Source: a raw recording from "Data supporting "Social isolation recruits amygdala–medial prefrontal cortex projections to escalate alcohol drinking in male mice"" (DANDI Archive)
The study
The authors ask how social isolation and the pathway from basolateral amygdala to medial prefrontal cortex affect alcohol drinking and neural responses to alcohol and social contact in male mice. Neurons are imaged through an implanted GRIN lens before or during isolation, in a cued two-bottle task or a resident-intruder task.

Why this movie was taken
It is one trial (28 of 30) of many, from a 15% alcohol versus water session during isolation; not chosen for its content, so it may be uneventful. Freely moving male mouse Cohort13b-M1-3, prelimbic cortex, one-photon imaging of GCaMP7f (brighter when a neuron is active). Some prefrontal trials or days include optogenetic stimulation of amygdala terminals; the caption does not say whether this one does. Left: background-filtered fluorescence. Right: each pixel minus its 25th percentile in the clip (a difference, not dF/F). 200 frames, 0-59.7 s, about 0.3 s apart, each averaging 3 raw frames. Cue light at 9.8 s signals about a minute of access to the alcohol bottle only; 57 alcohol licks are recorded from 35.1 to 42.7 s. Scale not recorded; no motion or bleaching correction was added; the view may be rotated or mirrored.

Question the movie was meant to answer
Does prefrontal activity change around the cue or alcohol licking, and if so in which cells and when?

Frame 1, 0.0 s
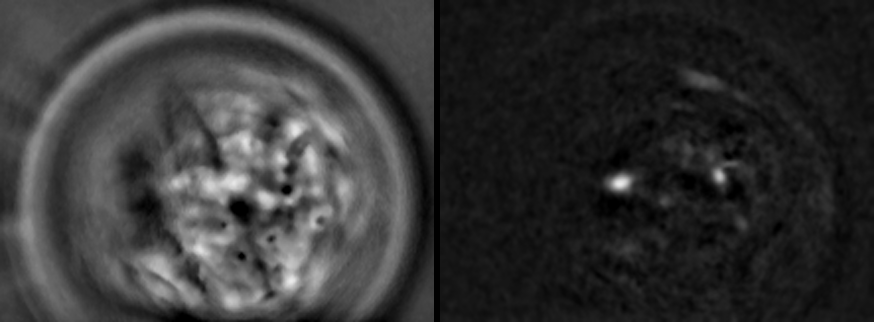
Prelimbic neurons in this mouse are sparsely active before the cue: two compact, soma-sized sources stand well above their own low level for the clip, while most of the visible tissue stays near its baseline. The stronger one lies at the edge of the textured tissue and the other deeper within it, beside a thin curved streak that could be a neurite or a tissue edge displaced by movement. A few fainter patches may be weakly active or out-of-focus cells. Since this is the first frame, both cells could be partway through a transient that began earlier.

Spikes open voltage-gated calcium channels, and GCaMP7f brightens as it binds the incoming calcium, then fades over hundreds of milliseconds or longer, so the signal reports recent firing rather than single spikes. The GRIN lens relays a patch of cortex in which bright tissue mixes resting indicator and scattered fluorescence from other depths; the dark streaks and spots are probably blood vessels, which absorb light and carry no indicator.

Prelimbic cortex receives excitatory input from the basolateral amygdala and is thought to help link cues to reward seeking. The test is whether particular cells change at the cue or during the later alcohol licking; the present activity is the pre-cue reference.

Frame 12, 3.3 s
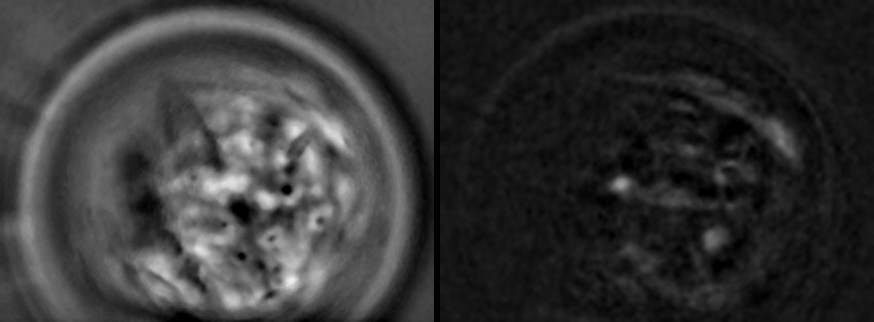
Before the cue, activity is passing between individual prelimbic neurons rather than changing across the population. The two cells active at the start are both losing calcium signal: the deeper one falls to about half within 2 s and to roughly 40% by 3.3 s, while the one at the tissue edge dims more slowly and still holds about 60%. GCaMP7f can halve within about 0.3 s after a brief response (PMC10060165), so both cells probably kept firing at falling rates, unless strong indicator expression slows calcium clearance here. A third, rounder source, absent at 0.6 s, appears by 1.2 s and then holds its level, consistent with a neuron that began firing and continued. Its softer outline suggests a soma below the focal plane.

The curved streak holds while the cell beside it fades, making a displaced tissue or vessel edge likelier than that cell's neurite. The bands across the middle of the tissue at 3.0-3.3 s fit a slight brain shift. The stretch of tissue margin that climbs steadily from 0 to 3.3 s does not: it grows too much for so small a shift, so active cells or processes blurred at the lens edge are likelier.

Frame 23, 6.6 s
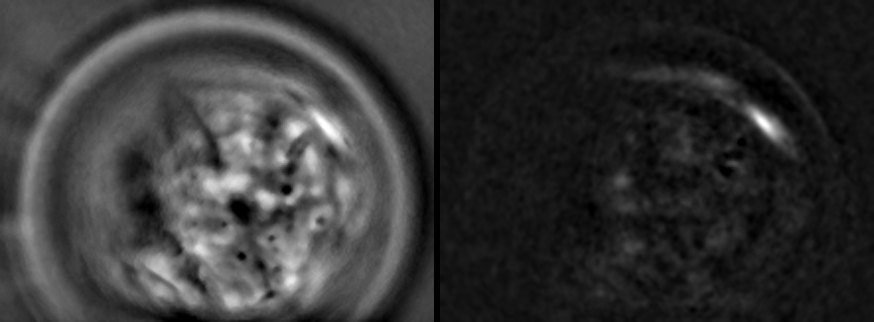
Still before the cue, activity moves to another part of the prelimbic field: a source on the margin across from the edge cell becomes the strongest in view. It changes little until 4.8 s, then climbs steeply through 6.6 s, by which time it also stands out in the filtered fluorescence. A progressive rise over nearly 2 s suggests sustained or accelerating firing, with calcium entering faster than the cell clears it. Its length along the margin probably reflects a soma stretched by aberration near the GRIN lens edge, or several active processes.

The hotspot intensifies while nearby vessels stay in place, and a weaker neighbouring spot fades after 5.4 s as the main one keeps rising, which favours separate active sources over a moving tissue edge. The fainter arc follows neither exactly and may mix out-of-focus activity with scattered light.

Meanwhile, the edge cell declines to about a third of its starting level and the rounder cell is almost gone by 6.0 s, consistent with both reducing their firing. With no cue yet, this turnover is spontaneous or tied to unrecorded behaviour.

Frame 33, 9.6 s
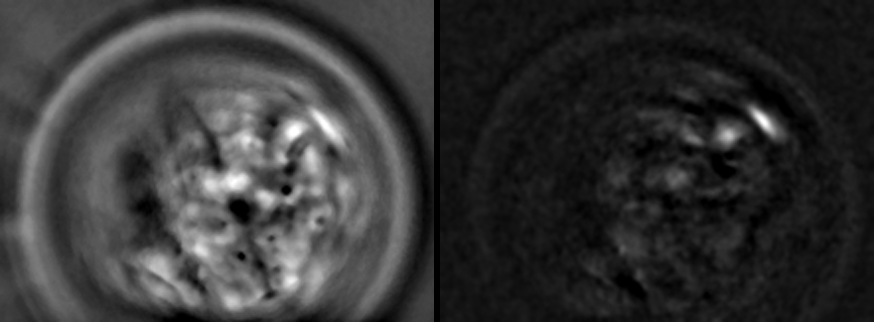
More prelimbic neurons become active just before the cue, joining the margin source rather than replacing it. The margin source stays strong, peaks around 7.5-8.1 s and then eases, as if its firing has passed its maximum. Next to it, deeper in the tissue, a round soma-sized source emerges at 7.2 s, climbs until about 8.7-9.0 s and then holds. A broader, dimmer source nearer the centre of the field is barely present at 8.1 s, peaks at 8.7-9.0 s and then slips back, probably an out-of-focus soma. These staggered onsets fit cells being recruited one after another, perhaps by shared input or the mouse's behaviour, rather than one synchronous volley.

The arc along the margin fades while the margin source remains bright, so it is not simply that source's scattered light. A small compact streak beside the round cell rises from 8.7 s. Dark-bright pairs beside vessels show a slight brain movement by 9.6 s, but it is too small to produce the streak, which is probably a fourth active cell or process.

All of this precedes the cue at 9.8 s, so elevated signal in these cells just afterwards would not by itself be a cue response.

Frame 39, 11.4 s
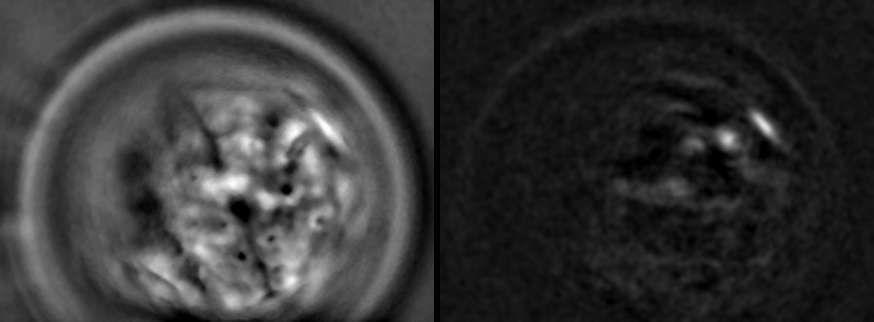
At the cue one already active prelimbic neuron steps up, but no new group of cells is recruited in the first 1.6 s. The round cell had levelled off from 8.7 to 9.6 s; in the first frame after the cue it jumps by about a quarter, peaks at 10.2 s roughly a third above its plateau, and is back near the plateau by 11.4 s. Brain movement does not explain the jump, because the tissue has largely returned by 10.2 s while the cell is at its brightest. That timing fits a brief extra burst of spikes near cue onset. A jump of the same size in this cell at 6.9 s, with no cue, means that one trial cannot tell a cue response from chance.

The small streak beside the round cell shows its own second rise, peaking at 10.8 s when vessels are almost still, so it is likely a weakly active neuron or process. The margin source keeps easing, more slowly than GCaMP7f would usually decay if firing had stopped, so it is probably still spiking at a falling rate. The central, out-of-focus source also declines slowly. The bands beside it at 11.4 s appear together with arcs and a faint lens rim, which suggests renewed brain movement rather than recruitment.

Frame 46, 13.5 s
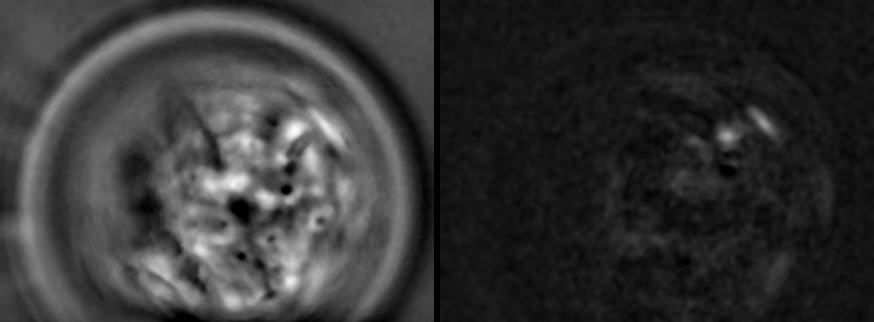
Activity in this part of prelimbic cortex is winding down, and no new group of neurons is clearly recruited by 3.7 s after the cue. The margin source keeps losing calcium signal steadily, from clearly the strongest in view to about level with the round cell by 13.5 s. Its decline began before the cue and is spread over seconds, so its firing is probably tapering rather than being shut off by the cue. The round cell roughly holds until about 12.3 s, then dims only modestly, which suggests it is still spiking. Their different time courses argue against a shared brightness or focus change as the main cause.

The small streak beside the round cell weakens but persists, while the central source spreads into a faint haze, too weak to assign to one cell. The bands around it vanish by 12.0 s, supporting movement as their cause. A faint elongated patch appears near the opposite margin at 13.5 s and could be one weakly active cell.

The dark spot below the round cell has deepened and lightened in step with that cell's brightness since before the cue. Background filtering around a bright source therefore explains it better than neuronal inhibition or a blood-flow change.

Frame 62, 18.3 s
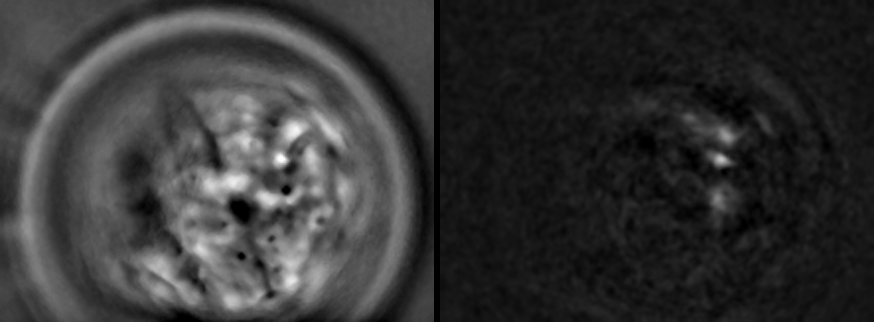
Activity passes to other individual neurons near the round cell rather than spreading through the prelimbic field. The margin source has faded to a faint remnant by 17.4-18.3 s, ending its long decline, while the round cell still holds signal and probably keeps firing. A broad, soft source on the far side of the dark spot becomes distinct by 16.8 s and persists, fitting an active soma below focus. Its onset is hidden by strong brain movement around 15.9 s, when dark-bright bands cross the tissue.

A compact source then appears beside the dark spot between 17.4 and 18.3 s, also standing out in the filtered fluorescence. Its fast, local rise suggests a burst of spikes in a better-focused neuron, though a small shift at the vessel could contribute. The streak and spot near the round cell at 14.4 s are less certain.

These changes come 7-8.5 s after the cue and well before licking, so neither event clearly explains them.

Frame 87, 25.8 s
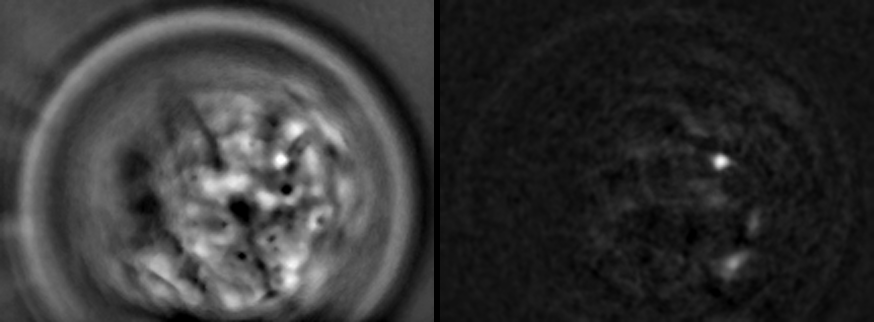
One prelimbic neuron now dominates while others come and go around it. The compact source beside the dark spot rises steeply from 18.3 to 19.5 s, stays the strongest in view, and only eases by 25.8 s. GCaMP7f would fade much sooner after one burst, so this cell is probably firing repeatedly for about 6 s. Its fixed position and persistence beside nearly stationary vessels now make the vessel shift I allowed for unlikely. The dark surround is deepest when the source is brightest, fitting background filtering better than inhibition of neighbours.

The round cell fades into haze by 23.4-25.8 s, suggesting its firing has wound down; a soft patch beside it brightens to about 20 s and fades with it. An elongated source deeper in the tissue appears by 20.7 s, nearly disappears at 24.6 s and weakly returns, while another near the opposite margin is clear by 24.6 s and persists. A margin arc jumps up within about 1 s around 19.2 s and then fades over several seconds with the tissue almost still, so it is probably active cells or processes blurred at the lens edge, not movement.

These staggered changes come 9-16 s after the cue and before the first recorded lick, so they are not lick responses; approach or other behaviour may contribute.

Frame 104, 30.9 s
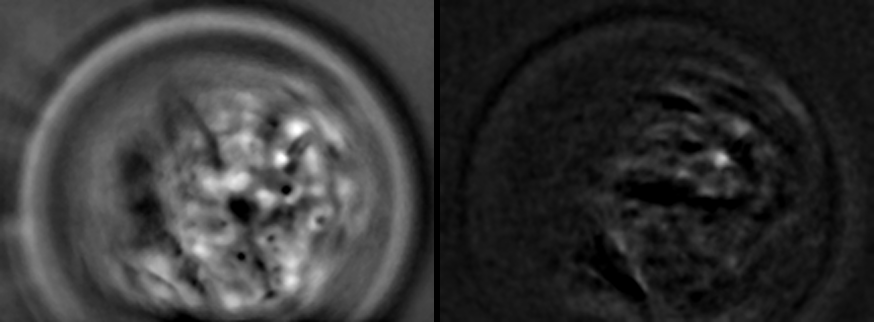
One prelimbic neuron stays active while its neighbours quiet down, so activity narrows rather than building toward the first lick. The compact cell beside the dark spot holds a nearly steady signal through 30.0 s, about 12 s after it emerged. GCaMP7f would have faded without repeated calcium entry, so this cell is probably still spiking. The elongated source that was weakly returning peaks near 26.7 s, while the one near the opposite margin is already declining. Both then fade over about 3 s to faint remnants, suggesting separate bouts of firing that taper off.

A margin arc strengthens from 27.6 to 30.0 s while the rest of the tissue looks stable, so active cells or processes stretched by lens-edge aberration are more plausible here than movement alone.

At 30.9 s, dark-bright bands beside vessels and a shifted lens rim indicate brain movement, so the dark strips are not inhibition. The mouse may be moving toward the bottle, but licking is still 4 s away.

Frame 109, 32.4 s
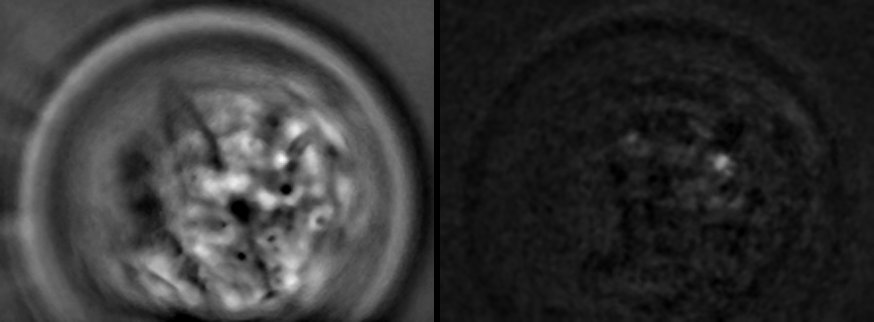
The compact prelimbic neuron beside the dark spot remains active while the brain shifts and settles around it. Its signal stays clear throughout and is only modestly lower by 32.4 s, some 14 s after it emerged, so the cell is probably still spiking, perhaps at a falling rate. It also drifts back slightly as the tissue returns, as expected of a soma embedded in that tissue.

The long dark strips and the bright patch near the margin strengthen together to about 31.2 s, persist until 31.8 s, then largely vanish by 32.4 s. Such paired changes fit displacement held for about a second, perhaps during a posture change, rather than a volley of firing or inhibition. The margin arc is also nearly gone, making its neuronal reading less secure, although real firing could have ended meanwhile.

A small, faint source across the tissue from the compact cell becomes distinct only at 32.4 s; it may be a weakly active neuron, but needs to persist. No broad recruitment is visible 2.7 s before licking.

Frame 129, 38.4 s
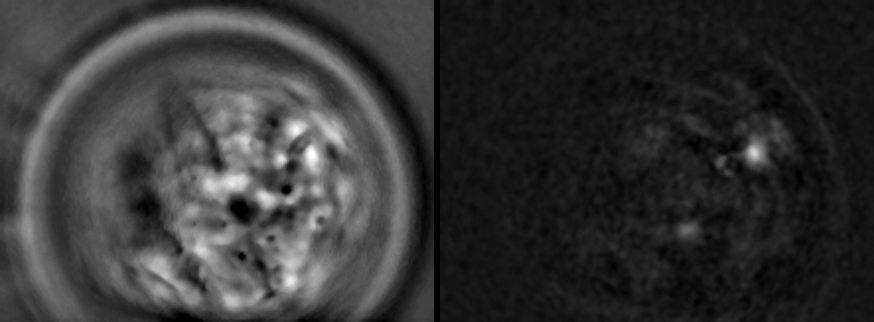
Two prelimbic neurons become active together a few seconds into alcohol licking, as the long-active compact cell winds down. Near the margin, on that side of the compact cell, a soma-sized source first shows at 37.5 s and is the strongest in view by 38.4 s, also standing out in the filtered fluorescence. A dimmer, softer source deeper in the tissue, probably an out-of-focus soma, is visible from 37.8-38.1 s and rises in step with it. These local rises beside nearly stationary vessels fit bursts of spikes better than movement, and their shared timing suggests a common input. Onsets about 2.5-3 s after the first lick could relate to drinking, but one trial with earlier spontaneous turnover cannot establish that.

The compact cell falls fastest between 30.6 and 34.2 s, before any lick, and then keeps fading, suggesting tapering firing rather than lick-triggered inhibition. The elongated source seen twice at 20-27 s brightens a third time around 33.3-34 s at the same place, so it is neuronal although movement overlaps its onset; it too fades. A diffuse patch on the margin strengthens from about 34 s, before licking, is brightest around 36.6-37.2 s and is easing by 38.4 s with the tissue almost still, again favouring some real activity. The faint source I flagged at 32.4 s does not persist distinctly.

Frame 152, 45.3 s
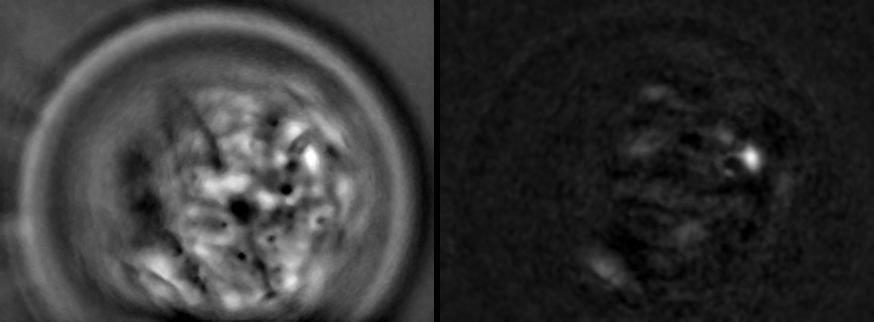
One prelimbic neuron is strongly active through the later part of the drinking bout, then begins to quiet around its end. The near-margin cell that emerged at 37.5 s climbs steeply to about 39 s and more slowly until about 40.8 s, stays near its peak through 42.0 s, and is clearly dimmer by 44.1-45.3 s. Several seconds of high GCaMP7f signal imply repeated spiking, and the slow decline suggests tapering firing. This overlap makes it the best candidate so far for a lick-related cell, though its late onset argues against a response to each lick or to bout start. Display saturation could hide variation at the peak.

The softer, deeper source peaks at about 39 s and then persists weakly, supporting a real out-of-focus neuron. More sources join before the bout ends: an elongated margin source steps up at 39.9-40.2 s and holds, and another near the opposite margin begins to rise at about 42 s and peaks near 44.1-44.4 s. Because the last lick is at 42.7 s, the latter starts during the final licks and is not purely a post-drinking response. A soft patch across the tissue from the near-margin cell also appears at about 42.6-43 s and persists. Bands at 45.3 s indicate renewed movement, so the final shape changes are less secure.

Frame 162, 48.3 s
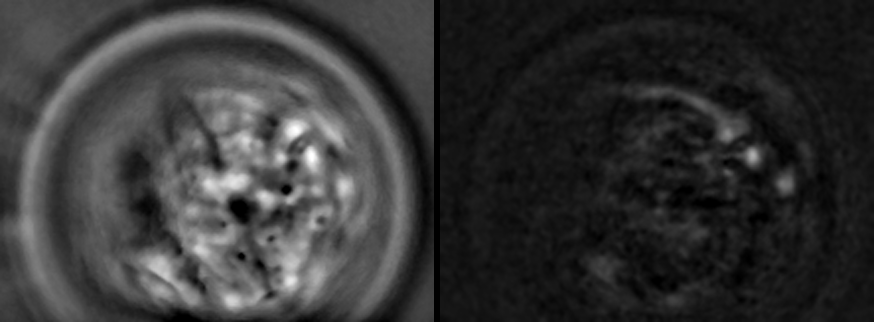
One prelimbic neuron keeps quieting after drinking while two others near the lens margin become active, so turnover between cells continues rather than activity stopping with the last lick. The near-margin cell active during drinking dims gradually but remains clear at 48.3 s, 5.6 s after that lick. GCaMP7f would probably have cleared sooner without further spikes, so its firing is likely tapering, and its link to licking itself is less specific.

A soma-sized source beyond it, closer to the margin, is faint by 45.9-46.2 s, becomes distinct by 47.4 s and holds to 47.7 s before easing slightly. This local rise fits a neuron starting to fire, perhaps with post-drinking behaviour. The elongated source near the opposite margin fades slowly to a weak remnant.

The margin arc returns by 45.9 s and persists. Its end climbs quickly from 45.0 to 46.2 s at the place of the round cell that was active around the cue, so that neuron is probably firing again. The rest of the arc grows far more than the small tissue shift could produce, so out-of-focus cells or processes stretched at the lens edge are likelier than displacement.

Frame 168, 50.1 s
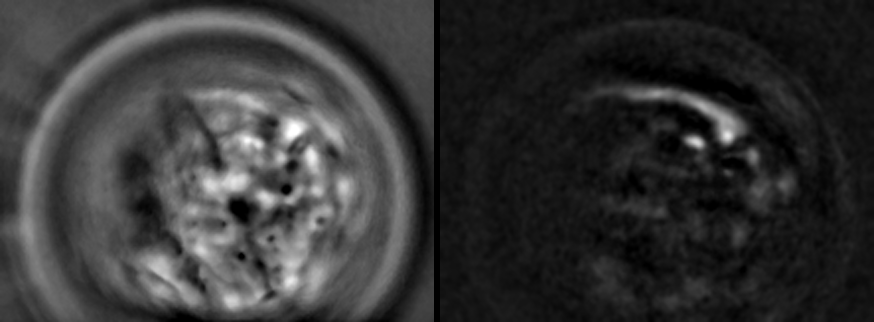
Prelimbic activity passes to cells deeper along the same stretch of lens margin as the two post-drinking cells quiet. The cell active during drinking dims from about 48.6 s to a weak remnant by 50.1 s, and the one beyond it loses about a third of its signal beside a new diffuse patch, so both are probably reducing their firing.

A compact source just deeper than the end of the margin arc is faint at 49.5 s, clear at 49.8 s and bright by 50.1 s, when it also stands out in the filtered fluorescence. This rise within about 0.6 s, beside nearly stationary vessels, fits a neuron beginning a burst of spikes, 7 s after the last lick. It lies exactly where the small streak beside the round cell appeared around the cue, so that streak was probably this same neuron firing more weakly.

The soma-sized spot at the arc's end, in the round cell's place, nearly doubles between 48.3 and 49.5 s and then roughly holds, a second burst in that neuron. The two neighbours have thus become active again in the same order as before. The arc brightens with the spot by more than the small shift here could add, so it probably carries out-of-focus active cells or processes; the dark band outside it fits background filtering.

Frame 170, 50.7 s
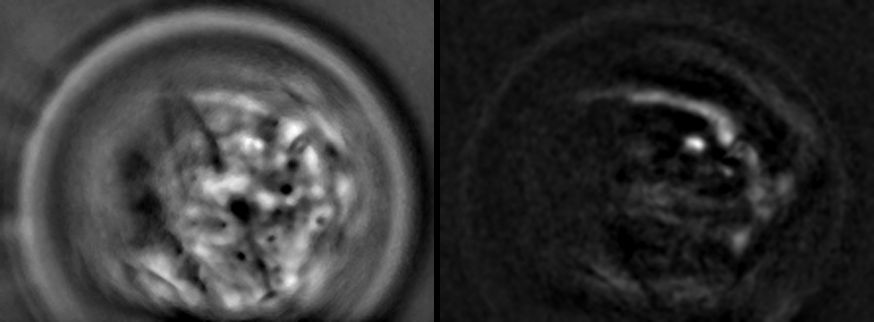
The compact neuron just deeper than the arc's end has finished its fast rise and is now sustaining its signal. It brightens a little more by 50.4 s and then holds to 50.7 s, so calcium entry is probably roughly balancing clearance as the cell keeps spiking.

The arc and the soma-sized spot at its end dim modestly over the same 0.6 s, while the compact cell does not. That difference argues against a shared brightness change, and fits either easing activity along the margin or the tissue edge shifting back.

Farther along the same side of the field, a small source strengthens from a faint patch at 50.1 s to a distinct spot by 50.7 s, possibly another neuron starting to fire. Its last step coincides with a reappearing lens rim and streaks at the far tissue edge, signs of renewed brain movement, so it needs to persist. These changes come about 8 s after the last lick, so they are not tightly linked to drinking.

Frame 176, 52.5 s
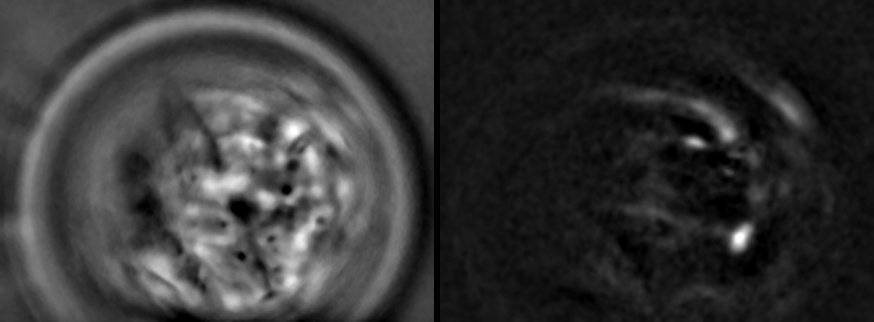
A prelimbic neuron farther along the margin ramps up to become the strongest in view, confirming the small source I flagged at 50.7 s as probable firing. It brightens at nearly every step until 51.9-52.2 s, then nearly levels off by 52.5 s. It stays in place while the earlier streaks at the far tissue edge fade, so movement is an unlikely cause. A climb over more than a second suggests repeated spikes adding calcium faster than the cell clears it. It comes 8-10 s after the last lick, so it is not tightly tied to drinking.

The compact cell near the arc's end dims slowly, probably tapering its firing; its narrower shape at 52.5 s, beside a deepening dark strip, may partly reflect a tissue shift. The arc weakens more along its length than at the soma-sized spot.

Outside the arc, a blurred streak strengthens from about 51.0 s and is at its brightest by 52.2-52.5 s, in parallel with the new cell. The tissue shifts by too little to produce so large a change, so this is probably another active cell stretched by lens-edge aberration.

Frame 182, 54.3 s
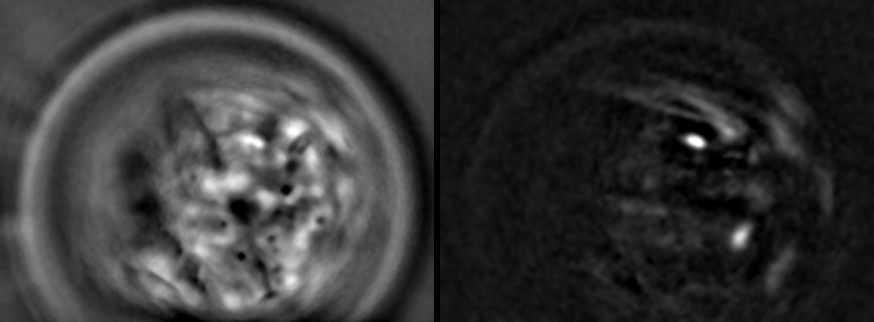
The compact prelimbic neuron near the arc's end fires again, while the cell farther along the margin winds down, so the strongest activity swaps between two cells already in use. The compact cell stays low until about 53.1 s, edges up by 53.7 s, then jumps by 54.0 s and holds, also standing out in the filtered fluorescence. This step probably reflects a second burst of spikes, so the earlier decline was a lull rather than the end of its activity. The margin cell dims gradually over about 1.5 s but stays clear, consistent with tapering firing.

From 53.4 s the lens rim returns and the arc splits into strands, signs of a slight brain movement. The streaks on the outer edge need another cause: the one outside the arc fades slowly from its 52.5 s peak, one near the opposite margin climbs steadily from 52.2 to 54.0 s, beginning before the movement, and a third between them rises through 54.3 s. Their separate time courses, and changes too large for so small a shift, suggest several active cells blurred at the lens edge. Movement could add slightly to the compact cell's step, but its neighbours do not brighten with it. At about 11 s after the last lick, the burst is not tightly tied to drinking.

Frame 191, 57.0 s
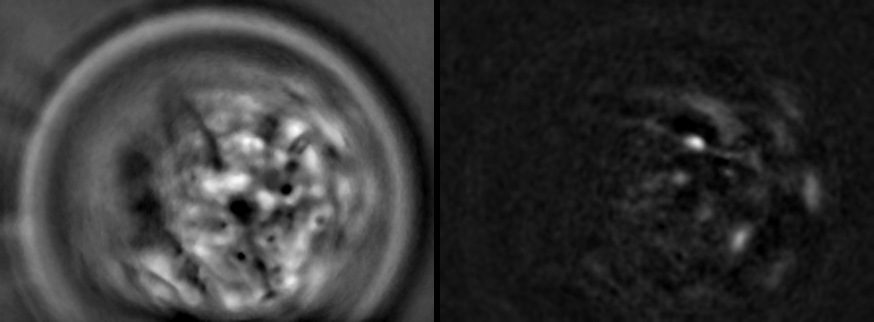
Activity moves on again: both cells that dominated after drinking quiet down while a neuron at the lens margin probably begins to fire. The compact cell near the arc's end holds its second burst until about 55.2 s, then dims gradually; it is still the strongest in view at 57.0 s but stands out less in the filtered fluorescence. The cell farther along the margin also fades slowly. Declines spread over 2 s or more suggest tapering firing, because GCaMP7f would probably clear sooner after a single burst.

An elongated source at the outer margin between these two cells is faint at 56.4 s and distinct by 57.0 s. It rises after the lens rim has faded, which favours a neuron stretched by edge aberration over movement. A small round spot deeper than the compact cell appears only at 57.0 s, with a fainter one beyond it; both need to persist.

The arc's end, in the round cell's place, has been fading steadily since before the lens rim reappeared, so its decline is mainly falling activity, with at most a small contribution from displacement. A thin line emerging beside the compact cell could be a neurite or a vessel edge. These changes come 12-14 s after the last lick.

